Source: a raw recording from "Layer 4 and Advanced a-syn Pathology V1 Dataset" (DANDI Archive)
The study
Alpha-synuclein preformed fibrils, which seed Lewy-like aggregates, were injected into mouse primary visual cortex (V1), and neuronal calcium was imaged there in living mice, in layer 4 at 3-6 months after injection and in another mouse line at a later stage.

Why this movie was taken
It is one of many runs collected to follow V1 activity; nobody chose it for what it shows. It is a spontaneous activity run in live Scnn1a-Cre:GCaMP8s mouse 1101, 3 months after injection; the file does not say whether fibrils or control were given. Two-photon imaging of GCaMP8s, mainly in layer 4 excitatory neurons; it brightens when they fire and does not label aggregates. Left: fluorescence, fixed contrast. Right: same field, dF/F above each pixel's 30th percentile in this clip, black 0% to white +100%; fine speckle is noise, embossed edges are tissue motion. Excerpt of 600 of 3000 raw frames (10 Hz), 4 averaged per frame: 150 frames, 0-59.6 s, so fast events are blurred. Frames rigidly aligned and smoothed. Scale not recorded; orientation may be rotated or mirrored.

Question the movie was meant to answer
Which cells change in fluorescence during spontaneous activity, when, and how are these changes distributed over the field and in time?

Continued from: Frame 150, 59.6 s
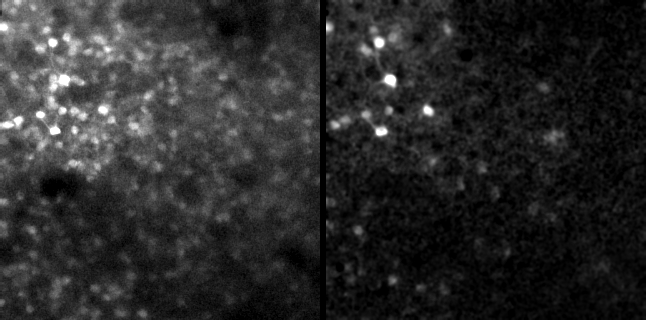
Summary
Layer 4 excitatory neurons in V1 fire when thalamic and recurrent excitation overcomes inhibition. Spikes admit calcium that brightens GCaMP8s, and pumps then clear it. Here the network stayed sparse: a few somata were active at once while most labelled neighbours remained near baseline. From 0 to 11.6 s, neurons took turns in bouts ranging from under a second to several seconds. After apparent brain movement at 12.4 s, several lower-field neurons brightened together at 13.2-13.6 s and were weak by 16.0 s. Staggered handovers followed, including a strong burst in the neuron beside the vessel-like gap at 26.4-26.8 s. At 42.0 s a partial ensemble formed in the crowd, grew to 43.6 s and faded over several seconds. Two crowd neurons fired intensely around 50-52.4 s, and another stepwise cluster ended the clip at 58.0-59.6 s. Diffuse signal rose and fell by about a tenth throughout, usually without blurring resting somata, so much of it is probably labelled dendrites and axons; in V1 layer 2/3 such neuropil signals are coherent over hundreds of micrometres [PMC5519560]. It does not show that somata fired.

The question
The movie answers this partly. Compact somata clearly change, as at 26.8 s (vessel-side neuron), 46.0 s (several crowd cells) and 59.6 s (intense crowd cells). Strong events concentrate in the crowded region, with others in the lower field and scattered outliers; labelling density and optical access may bias this. Timing is mostly staggered, with partial clusters near 13.2, 42.0, 49.6 and 59.2-59.6 s and no travelling wave. The 13.2 s cluster clearly exceeds what independently timed bouts would give, the 42.0 s one modestly within the crowd, and the last two do not. Blur and the ragged edge from 12.4 to about 15.6 s make weak signals then unreliable. Most soma-sized dark holes are silent cells outlined by brighter tissue rather than signs of motion. Averaging hides single spikes and fast order, and saturated dF/F hides peak size. Effects of alpha-synuclein cannot be judged without treatment identity, aggregate labelling or a comparison group.

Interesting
1. Some crowd neurons recur: of ten crowd cells active at the end, eight were also active at 42.0-43.6 s, but only one at 13.2-13.6 s. They could form a loosely recurring ensemble, or simply be excitable or easily detected cells. I am fairly sure of the recurrence and unsure of an ensemble. Segmenting cells in all 3000 frames and comparing co-activity with time-shuffled traces would test it.

2. Two clusters followed apparent tissue movement (12.4 s, then 13.2 s; 40.8-41.6 s, then 42.0 s). Arousal or locomotion may recruit the cells. Confidence is low: behaviour is unseen, and over the whole clip movement and recruitment tend to coincide rather than movement leading. In darkness, layer 4 excitatory cells were largely unresponsive to locomotion [PMC5030095]. Pupil and running records, plus a calcium-insensitive fluorophore to control for motion, would test this.

3. Some neurons stay bright for seconds; about a tenth of bouts outlast 4 s, whereas jGCaMP8s falls by half in about 200 ms in mouse brain [PMC10060165]. Prolonged spiking is likely; slow calcium clearance or strong buffering by the indicator is possible. I am moderately sure. Simultaneous cell-attached recording would separate these, and comparing fibril and control mice would test a link to pathology.

